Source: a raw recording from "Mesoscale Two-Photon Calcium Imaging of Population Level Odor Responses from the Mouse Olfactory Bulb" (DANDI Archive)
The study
The authors image the glomerular layer on the dorsal surface of both olfactory bulbs in awake, head-fixed mice on a running wheel, to ask how odours are represented across the population of glomeruli, during an odour and after it ends.

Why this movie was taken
It is one excerpt of a long session in which eleven odorants and mineral oil were given as 1 s pulses every 20 s in pseudorandom order; it was not chosen for what it shows. Male Thy1-GCaMP6f mouse with a chronic cranial window; GCaMP6f brightens as calcium rises. Two-photon mesoscope, single plane 50-150 µm deep, three stitched strips; black margins were not scanned. Top: fluorescence. Bottom: change from the mean before the first odour (dark grey none, white a rise, black a fall; -18% to +60%), smoothed more than the top. 5 µm per pixel; 152 frames, 0 to 59.31 s, about 0.39 s apart, each the average of 6 raw frames. Odours: allyl sulfide 5.8-6.8 s, 2-methylpyrazine 25.8-26.8 s, trans-cinnamaldehyde 45.8-46.8 s. Recorded wheel speed is 0.0 throughout. No motion or bleaching correction, so shifts can mimic changes, especially at edges and bright spots. The view may be rotated or mirrored.

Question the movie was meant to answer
Does fluorescence change around each odour pulse, and if so where, when and for how long, and does it differ between odours?

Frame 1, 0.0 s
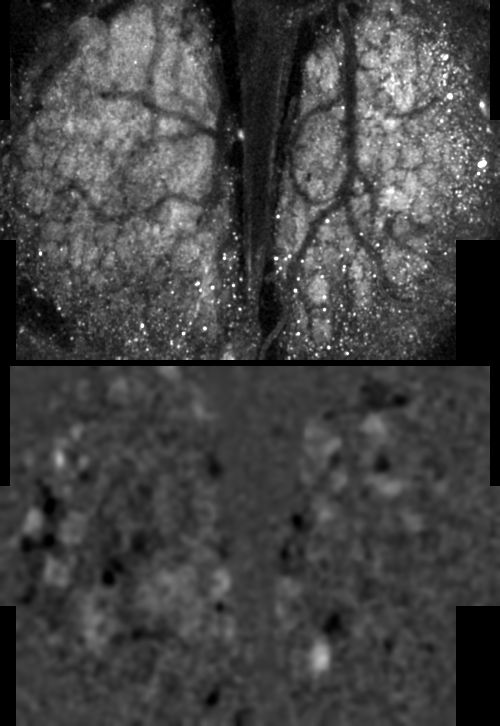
These are the two olfactory bulbs of an awake mouse, separated by the dark midline cleft. Each glomerulus, a ball of neuropil, normally collects axons from sensory neurons expressing one odorant receptor, which excite the apical tufts of its mitral and tufted cells. Periglomerular and short-axon cells adjust that drive within and between glomeruli. Some Thy1-GCaMP6 lines label mitral cells, while others label the granule layer more brightly (PMC4177405). The line is not stated here, but a signal organised in glomerulus-sized patches should chiefly report calcium in the tufts of the bulb's output neurons. Those tufts probably form the pale, rounded patches, while surface vessels block the light as dark branches. The scattered bright points are about cell-body size, but the frame cannot identify them.

The experiment will ask which glomeruli three chemically different odorants recruit or suppress, and whether activity outlasts each 1 s pulse.

No odour has arrived yet, but the bulb is not silent. A few glomerulus-sized patches sit above their pre-odour mean, most strongly one near the midline in the bulb with the large forked vessel, while other patches sit below it. This probably reflects ongoing firing that waxes and wanes glomerulus by glomerulus, some of it driven by breathing.

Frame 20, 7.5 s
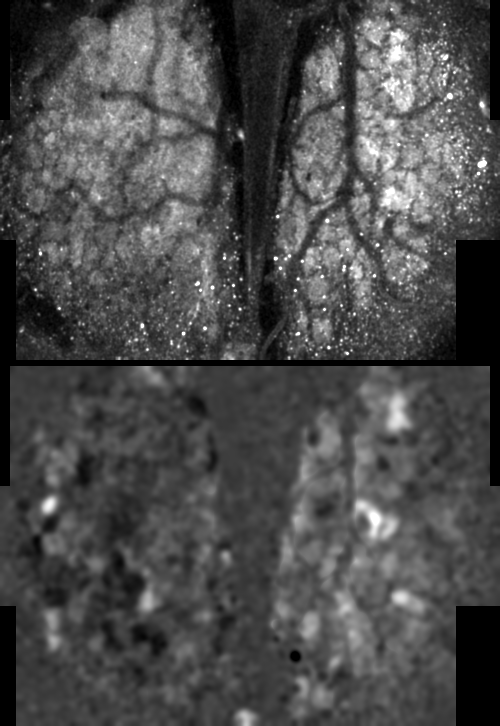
Allyl sulfide has probably recruited the tufts of at least one glomerulus in the forked-vessel bulb; the broader rise there now is less certain. Before the odour, activity came and went: one glomerulus brightened alone at 1.2 s while much of that bulb dipped, and a weak shared rise passed at 4.3 s, consistent with spontaneous or breathing-linked drive.

At 6.3 s, 0.5 s into the pulse, two glomeruli between the midline and the main vessel lit. One had faded by the next frame. The other, at the midline edge far from the fork, stayed 40–57% above baseline through 7.1 s while its bulb averaged near baseline, and was down to about 20% at 7.5 s. It brightened equally in raw fluorescence and the tissue held its place to within a micrometre, so this is tuft activity rather than movement.

At 7.5 s, 0.7 s after offset, other glomerulus-sized patches across the vessel brighten on top of a bulb-wide rise averaging 14%. Odour delivery, sniff timing and GCaMP6f kinetics could explain this lag, but so could a burst of sniffs, which raises the whole bulb's output-neuron signal even in clean air (PMC3610170).

The opposite bulb had one glomerulus near its midline raised at 6.3–6.7 s and a weak diffuse rise at 7.1 s; it now shows only scattered rises among dips. Each bulb is fed by its own nostril, so unequal airflow could explain the asymmetry, as could different imaging depths.

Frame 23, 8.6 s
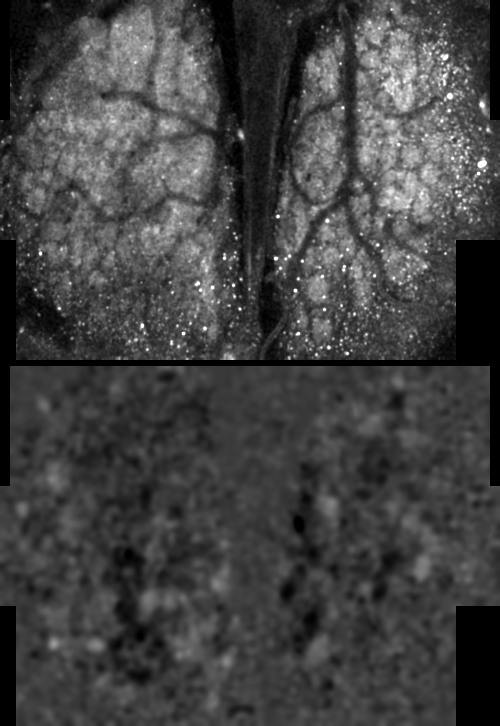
The output neurons' tufts have returned to about their pre-odour calcium level, so this response ended quickly. The forked-vessel bulb's average fell from 14% at 7.5 s to about 5% at 7.9 s, and little stands out by 8.6 s. Such a fast drop is plausible for GCaMP6f once firing falls, so the 7.5 s peak probably reflects a brief burst, perhaps within one or two sniffs, rather than sustained odour-driven firing.

The midline-edge glomerulus that lit during the pulse behaved differently: it was still about 20% above baseline at 7.9 s and reached baseline at 8.2 s, after roughly two seconds of activity. The bulb-wide rise fits a single synchronous volley. Because similar, weaker events also occurred before the odour, this one pulse cannot firmly tie that broad burst to allyl sulfide. In the opposite bulb the near-midline glomerulus that was raised during the pulse flared again at 7.9 s and was gone by 8.2 s.

Small dips remain in the opposite bulb and now line the midline side of the forked-vessel bulb. Inhibition from periglomerular or short-axon cells could cause them, but so could loss of ongoing drive below the level that set the baseline.

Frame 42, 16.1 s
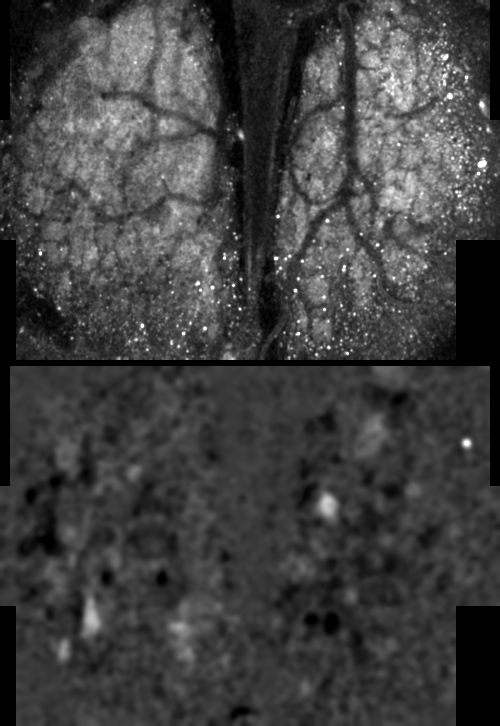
The forked-vessel bulb's output neurons keep producing brief calcium rises without new odour, so the broad rise at 7.5 s cannot be credited to allyl sulfide with confidence. At 9.8 s, 3 s after offset, many glomerulus-sized patches brighten across that bulb, among them the midline-edge glomerulus that lit during the pulse; they fade by 11.0 s. An equally broad volley comes and goes at 12.2 s, and a weaker rise runs from 14.5 to 15.3 s. A sniff or arousal-linked volley could drive many tufts together, and residual odour could contribute to the first rise. The tissue did not move sideways by even a micrometre, and the brightening follows glomeruli, so these are probably real volleys. The opposite bulb stays flat or slightly dim during them.

One round glomerulus between the midline and the main vessel follows its own course. It lit briefly at 6.3 s, dipped while its neighbours rose at 9.8 s, peaked at 12.2 s, stood out almost alone at 12.6 s, rose again at 14.1 s, and flares at 16.1 s. Such focal recurrence suggests its mitral and tufted cells share intermittent drive, perhaps spontaneous or breathing-linked. The opposite bulb brightens weakly and diffusely at 13.7 s, so these fluctuations need not be synchronous across bulbs.

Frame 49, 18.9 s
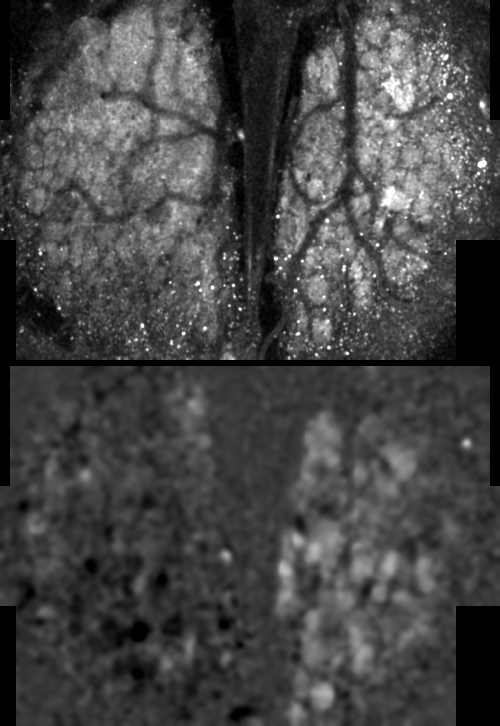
The forked-vessel bulb's output neurons have just produced another widespread calcium rise, 12 s after allyl sulfide ended and well before the next odour. Between 18.5 and 18.9 s the bulb went from slightly below baseline to about 10% above it, with many glomerulus-sized patches brightening together, while the opposite bulb stayed mottled with small dips. A strong inhalation could have driven these tufts together, or centrifugal input could have raised their excitability. From 17.7 to 18.5 s glomeruli along the midline and beside the vessel had been dark, averaging a few percent below baseline, so a lapse in their drive, or inhibition, preceded the volley. The tissue did not shift sideways between the two states, so displacement does not explain the reversal. The two clusters across the vessel brighten plainly in raw fluorescence too.

Before this, activity was focal and asynchronous. The glomerulus lit at 16.1 s was quiet by 16.5 s, when a neighbour nearer the fork lit and stayed raised through 17.3 s. A lateral patch at 17.7 to 18.5 s preceded the broad rise. Separate glomeruli thus seem to have their own intermittent drive, a fluctuating baseline against which the next odour must be judged.

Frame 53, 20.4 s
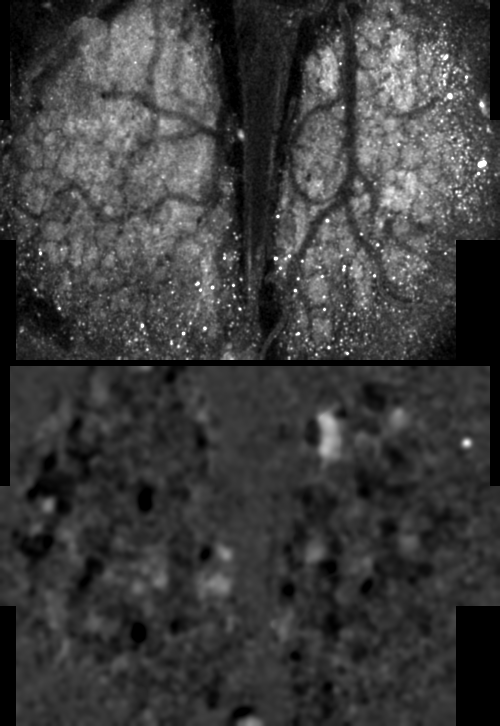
The forked-vessel bulb's output neurons stayed raised together at 9–10% from 18.9 to 19.6 s, faded at 20.0 s and were slightly below baseline by 20.4 s. This odour-free episode lasted at least as long as the brief rise after allyl sulfide, so neither breadth nor a duration of about a second marks an odour response here.

The two clusters across the vessel also dimmed in raw fluorescence, and tufts along the midline edge faded in step, as expected if a shared drive ended, perhaps a run of strong sniffs or an aroused state. The tissue kept its place throughout, so the common decline is better read as activity than as movement.

Activity is focal again. One elongated glomerulus beside the midline, at the end farthest from the fork, stands out strongly now while its bulb as a whole sits below baseline. Its tufts are probably firing on their own; the dark strip on its midline side belongs to neighbouring tissue that is below baseline. Two weaker patches appear near the midline in the opposite bulb.

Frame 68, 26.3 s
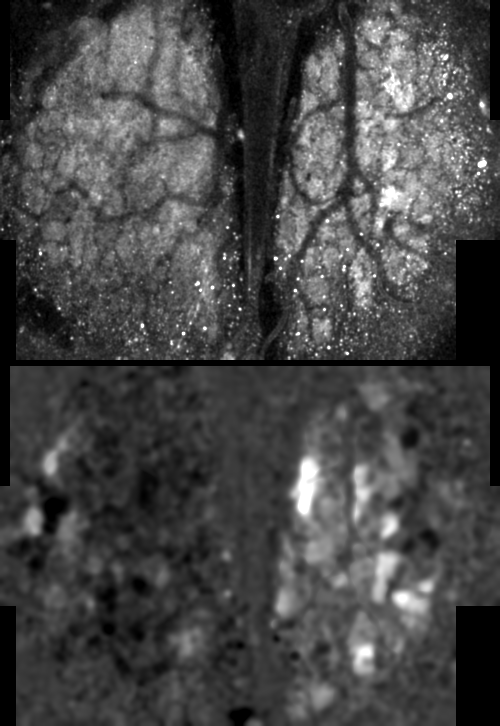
The forked-vessel bulb's output neurons are probably responding to 2-methylpyrazine. About 0.5 s into the pulse, several separate glomerulus-sized patches flank the fork, far brighter than the weak rise through this bulb at 21.2 s. The bulb was nearly quiet at 25.1 s. Clusters across the vessel and beside a fork branch also brighten in raw fluorescence, as expected if sensory axons are driving a subset of tufts. An inhalation-linked volley remains possible: strong rises occurred without odour, and a weak one was already under way at 25.5 s, just before the pulse. The brightest patch, an elongated pair of glomeruli at the midline edge, had begun to rise then too, before jumping to the display ceiling. It includes the glomerulus that lit during allyl sulfide, so that one is not selective for a single odour.

The opposite bulb stays mostly flat or dim, with a few lateral glomeruli raised beside others that are low.

The elongated glomerulus lit at 20.4 s switches between states while the tissue stays in place: it brightened again at 22.4 s and was below baseline at 23.6 and 24.4 s, when the glomerulus on its midline side lit separately. That fits neighbouring tufts with independent, intermittent drive. A different midline-edge glomerulus beside the fork flared alone at 25.5 s.

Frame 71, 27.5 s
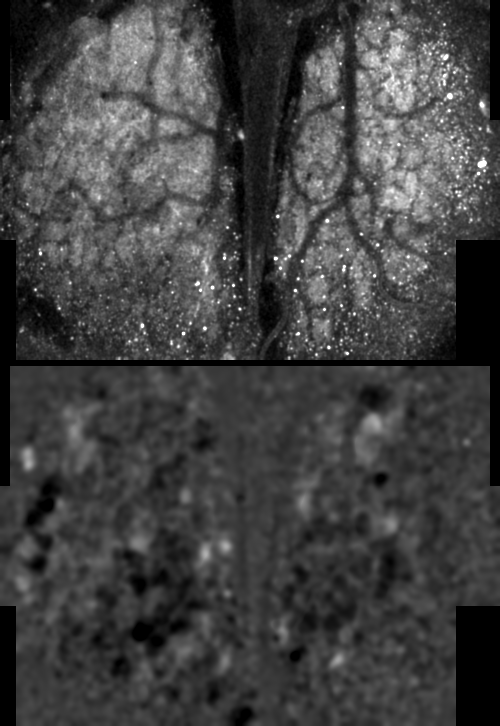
The forked-vessel bulb's output neurons let their calcium fall before the 2-methylpyrazine pulse was over. By 26.7 s the bulb's average had halved and most patches around the fork had dimmed, and by 27.5 s, 0.7 s after offset, nearly all were at baseline, with the clusters in raw fluorescence dimming too. Firing probably dropped early, as expected if one inhalation drove the burst, or if receptor adaptation and periglomerular inhibition curtailed it.

The patches faded at different rates. The elongated midline patch stayed near its peak at 26.7 s and, like the strip beside the main vessel, was still raised at 27.1 s. The tissue did not move, so these glomeruli probably held their drive for longer, although a clipped, larger peak would also take longer to decay.

Small dips now surround the fork; inhibition after excitation is possible, but similar dips occurred without odour. A fresh patch beside the main vessel, far from the fork, looks like renewed background activity. The opposite bulb shows no clear response.

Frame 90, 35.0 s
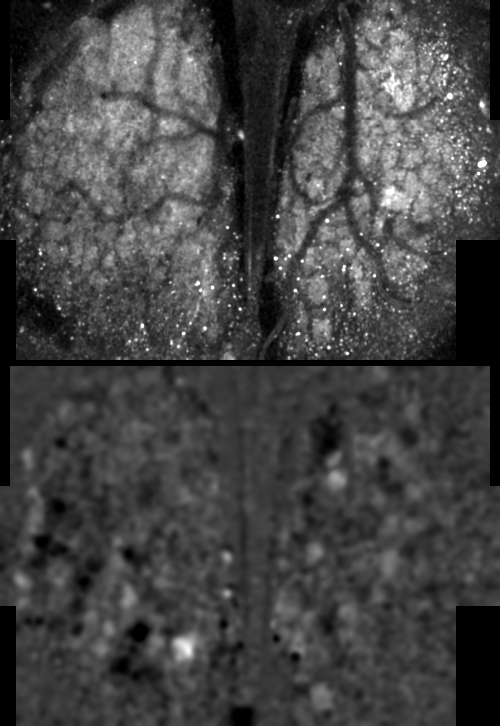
Eight seconds after 2-methylpyrazine, the output neurons show no sustained bulb-wide after-response, and activity has gone back to isolated glomeruli. In the forked-vessel bulb the strongest event is one round glomerulus between the midline and the main vessel, which flares alone at 31.0 s and again, brighter, at 32.2 s, as it did at 12.6 and 16.1 s. Round, glomerulus-sized dips then follow at 32.6–33.4 s, when this bulb averages 3–5% below baseline without any shift of the tissue; they could reflect inhibition or a lapse in breathing-linked drive. The cluster across the vessel beside the fork is modestly raised again at 35.0 s, also in raw fluorescence.

In the opposite bulb, one small patch near its midline, in the part dense with bright points, is raised from 30.2 to 31.4 s, gone at 31.8 s, returns at 33.4 s and is strong at 35.0 s. The same patch was raised during and just after the allyl sulfide pulse and again at 15.7 s. Intermittent spontaneous or breathing-linked drive to one glomerulus is likely, and a delayed odour effect is not demonstrated. A lateral glomerulus there also flares for a single frame at 32.2 s.

The dips around the fork after the pulse had mostly cleared by 31.4 s.

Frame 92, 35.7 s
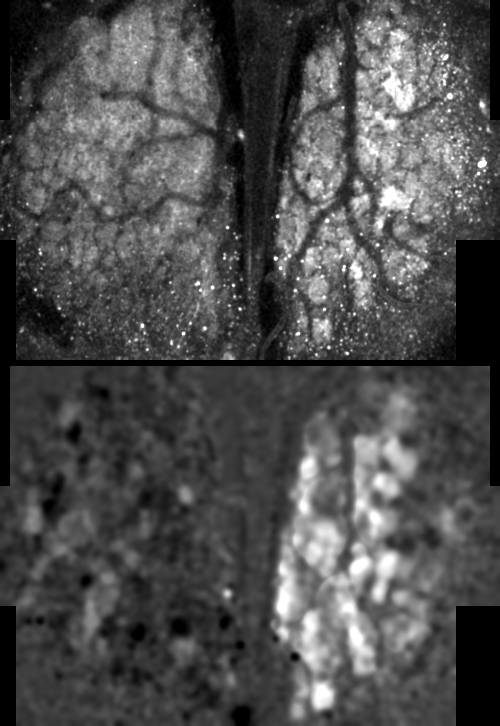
The forked-vessel bulb's output neurons have produced a massive, abrupt calcium rise with no odour present, about 9 s after 2-methylpyrazine ended. At 35.4 s only a few patches stood out; one frame later the bulb averages 25% above baseline, and many glomerulus-sized patches on both sides of the main vessel are strongly raised, to different degrees, while the lateral flank responds weakly. Raw fluorescence brightens too, the vessel gaining only about a third as much as the neuropil, and the tissue has not moved sideways, so displacement does not explain this. A small change of depth near the midline cannot be ruled out.

The opposite bulb remains mottled, and its 35.0 s flare had faded by 35.4 s. Such one-sidedness favours a strong inhalation through one nostril over general arousal, which should usually reach both bulbs. In other work, sniff bursts in clean air raise the whole bulb's output-neuron signal (PMC3610170), and plugging one nostril lowers glomerular activity on that side (PMC13116878). Different imaging depths in the two bulbs remain an alternative.

This weakens the 26.3 s attribution to 2-methylpyrazine, because the same raw clusters across the vessel now brighten without odour.

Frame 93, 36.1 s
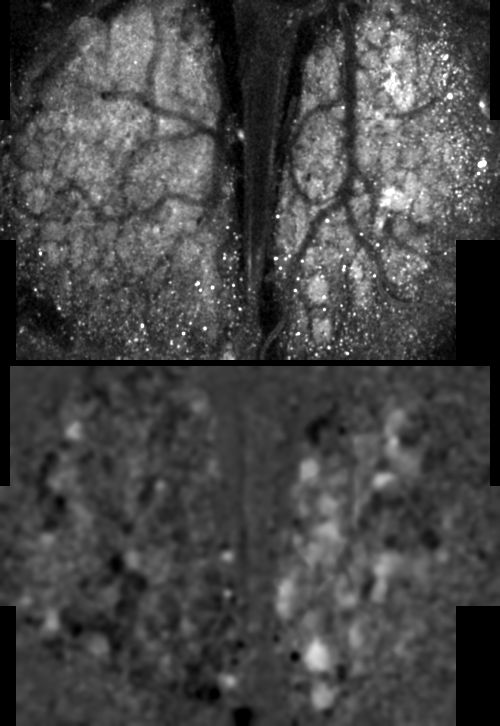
The output neurons' broad calcium rise has dropped to about a third within one frame, so the shared drive was probably a brief volley, such as one strong inhalation, rather than sustained firing. Tufts beside the main vessel and along much of the midline edge are only weakly raised. GCaMP6f can fall this fast once firing stops, and since the tissue neither shifted as the rise began nor as it ended, tissue returning to place does not account for the midline edge fading in step.

Not all glomeruli dropped equally. One between the fork branches still stands out strongly, also in raw fluorescence, as bright as at the peak, with a weaker neighbour farther from the fork. Their tufts may have kept firing through prolonged sensory input or weaker periglomerular inhibition. The elongated glomerulus near the end of the bulb farthest from the fork is now dark; inhibition could hold it down, but it has dropped below baseline on its own before, so a pause in its own drive is as likely. The opposite bulb shows only reshuffled small spots.

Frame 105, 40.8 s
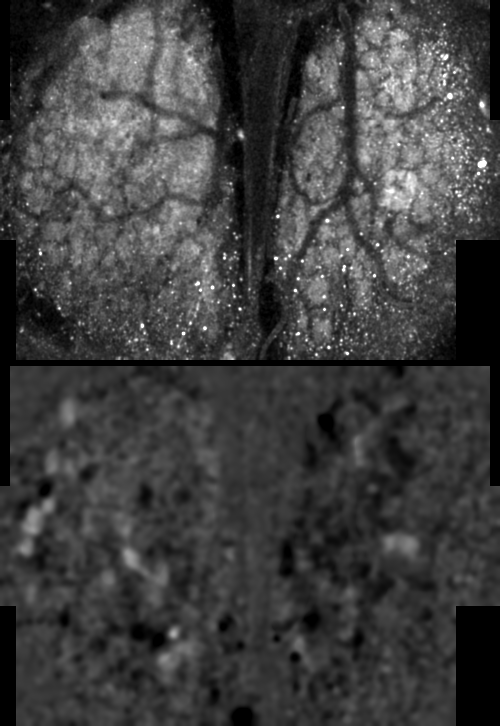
The forked-vessel bulb's output neurons ended their volley, produced a weaker shared rise and are again slightly below baseline, still without odour. The glomerulus between the fork branches, bright at 36.1 s, remained raised at 36.9 s but was quiet by 37.3 s, so its tufts outlasted their neighbours by less than a second. A faint rise on the midline side at 38.5 s became bulb-wide at 38.9 s, averaging 8–9%, stayed near 6% through 39.7 s and had mostly faded by 40.1 s. Another inhalation could drive it.

The elongated glomerulus at the end farthest from the fork was well below baseline at 36.9 s, lit strongly at 39.3 s, then was dark again at 40.8 s. The tissue did not shift during these reversals, so its tufts probably move between firing and pause, with inhibition or lapsing sensory drive behind the pauses.

At 40.8 s the cluster across the vessel beside the fork brightens almost alone, also in raw fluorescence, while nearby tissue dips. Its recurrence since 35.0 s supports intermittent local drive. The opposite bulb's lateral glomeruli also fluctuate one by one, bright ones beside dark ones.

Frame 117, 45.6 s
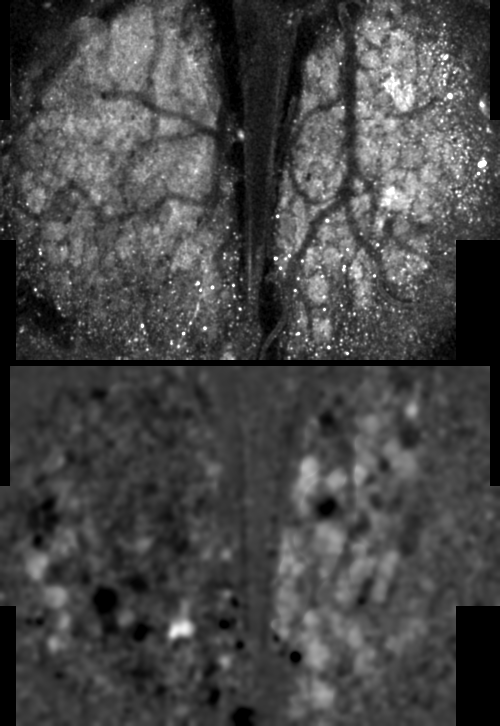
The forked-vessel bulb's output neurons have begun another widespread calcium rise just as trans-cinnamaldehyde is due. At 44.8 s only a few patches near the main vessel were raised. By 45.6 s many glomerulus-sized patches on both sides of it brighten, as do the two clusters across the vessel in raw fluorescence, and the bulb averages about 10% above baseline. The pulse starts at 45.8 s, so unless the averaged frame overlaps its onset, this is probably another inhalation-linked volley, and any odour response may ride on a raised baseline. The round glomerulus between the midline and the main vessel is dark amid this rise, as it was in the 9.8 s volley, so it may be suppressed when its neighbours are driven.

In the opposite bulb, a small patch near the midline flares strongly. It neighbours the one that flared at 31.4 and 35.0 s, about 0.1 mm away, so at least two glomeruli there have intermittent local drive.

Earlier, a weak rise reached both bulbs at 42.4 s and had mostly gone one frame later, with a second, weaker one at 43.2 s. Its brightest patches faced each other across the midline, so bilateral sensory or centrifugal drive is possible.

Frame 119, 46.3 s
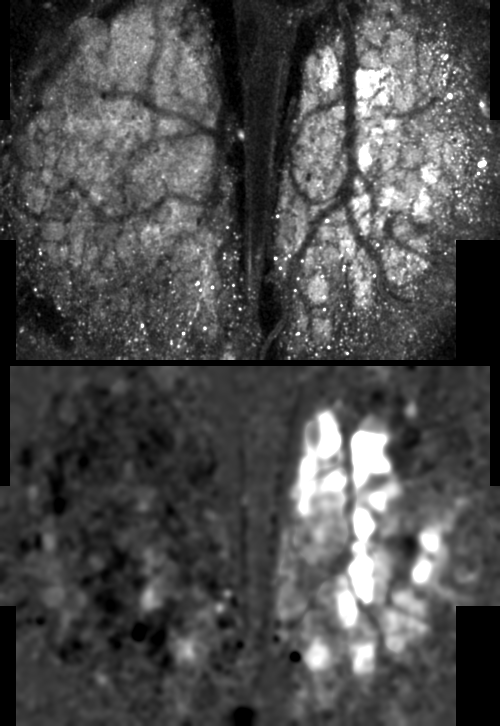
The forked-vessel bulb's output neurons now give the movie's clearest odour-locked response, 0.5 s into trans-cinnamaldehyde. The 45.6 s rise had subsided only partly by 46.0 s, to about 6% on average, but most glomeruli that now respond, including the lateral pair and much of the row across the vessel, were then near baseline. Within one more frame, discrete glomeruli lining both sides of the main vessel, flanking the fork and forming a lateral pair exceed the display ceiling, and many brighten in raw fluorescence.

Sensory axons probably drive these tufts strongly on the first odour-laden inhalation. Neighbouring glomeruli rise weakly or not at all, and the midline border beside the fork brightens only a little, so receptor selectivity explains this better than the earlier diffuse volleys, whose patterns resemble one another but not this one; the tissue did not move. The pattern is also stronger than at 26.3 s and includes different glomeruli, suggesting odour specificity, though one trial cannot prove it.

The opposite bulb stays flat or slightly dim, and its flare has faded. Unequal nasal airflow or imaging depth could explain the asymmetry; inhibition between bulbs is speculative.

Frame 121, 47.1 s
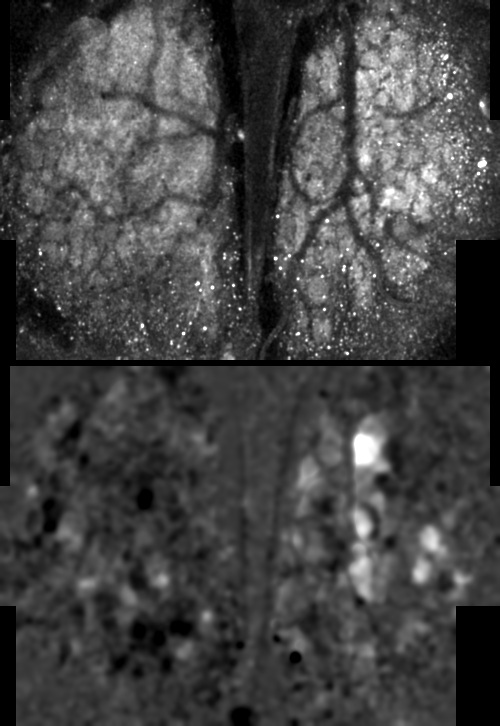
The forked-vessel bulb's output neurons are losing calcium glomerulus by glomerulus rather than all at once. Tufts between the main vessel and midline, and those around the fork, were already dimming at 46.7 s, just before trans-cinnamaldehyde ended. The row across the main vessel and the lateral pair were still at or near the display ceiling then, and remain raised at 47.1 s, 0.3 s after offset. The glomerulus across the vessel and farthest from the fork is strongest.

Early fading suggests drive fell during the pulse, perhaps between inhalations or through receptor adaptation and periglomerular inhibition. The persistent tufts may receive longer sensory drive, but clipping hides their peaks: a larger response decaying at the same rate would also stay visible longer. Unlike the earlier collapses, this graded, spatially stable decay supports a real odour response. A dark crescent flanking one persistent glomerulus could be local inhibition or tufts whose ongoing drive has paused; the tissue has not shifted. The opposite bulb still shows only scattered spots and dips.

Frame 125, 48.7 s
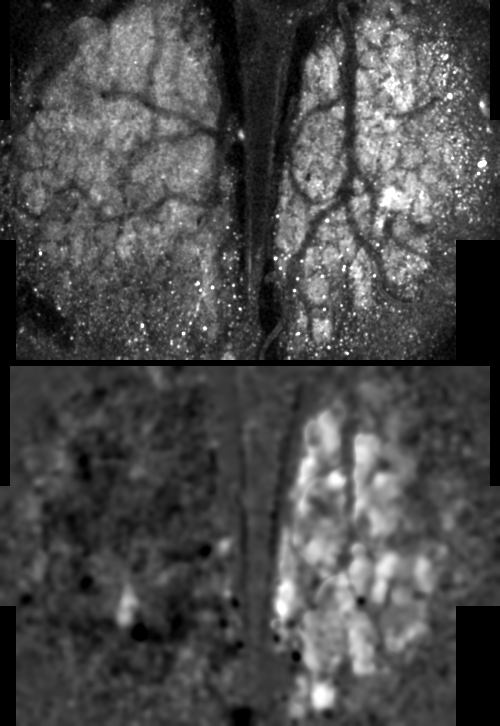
The forked-vessel bulb's output neurons finished their trans-cinnamaldehyde response, then produced a separate, broader calcium rise. The persistent row across the main vessel and the lateral pair weakened by 47.5 s and were near baseline by 47.9 s, 1.1 s after offset. At 48.3 s most of this bulb brightened within one frame, and at 48.7 s it averages 21% above baseline.

This does not simply replay the odour pattern: the strongest odour-responsive glomerulus is only moderately raised, while tufts along the midline and beyond the fork join in. The pattern resembles the odour-free volley at 35.7 s more closely, so another strong inhalation probably drove many glomeruli together. It also resembles the trans-cinnamaldehyde pattern more than the earlier volleys did, so residual odour or a delayed after-response cannot be excluded. The tissue stayed within a micrometre of its place; a small change of depth near the fork remains possible. The opposite bulb stays mostly flat or dim, with one small patch.

The dark crescent noted at 47.1 s outlasted its bright neighbour, fading only after 47.9 s, which favours local inhibition or a pause in drive over movement.

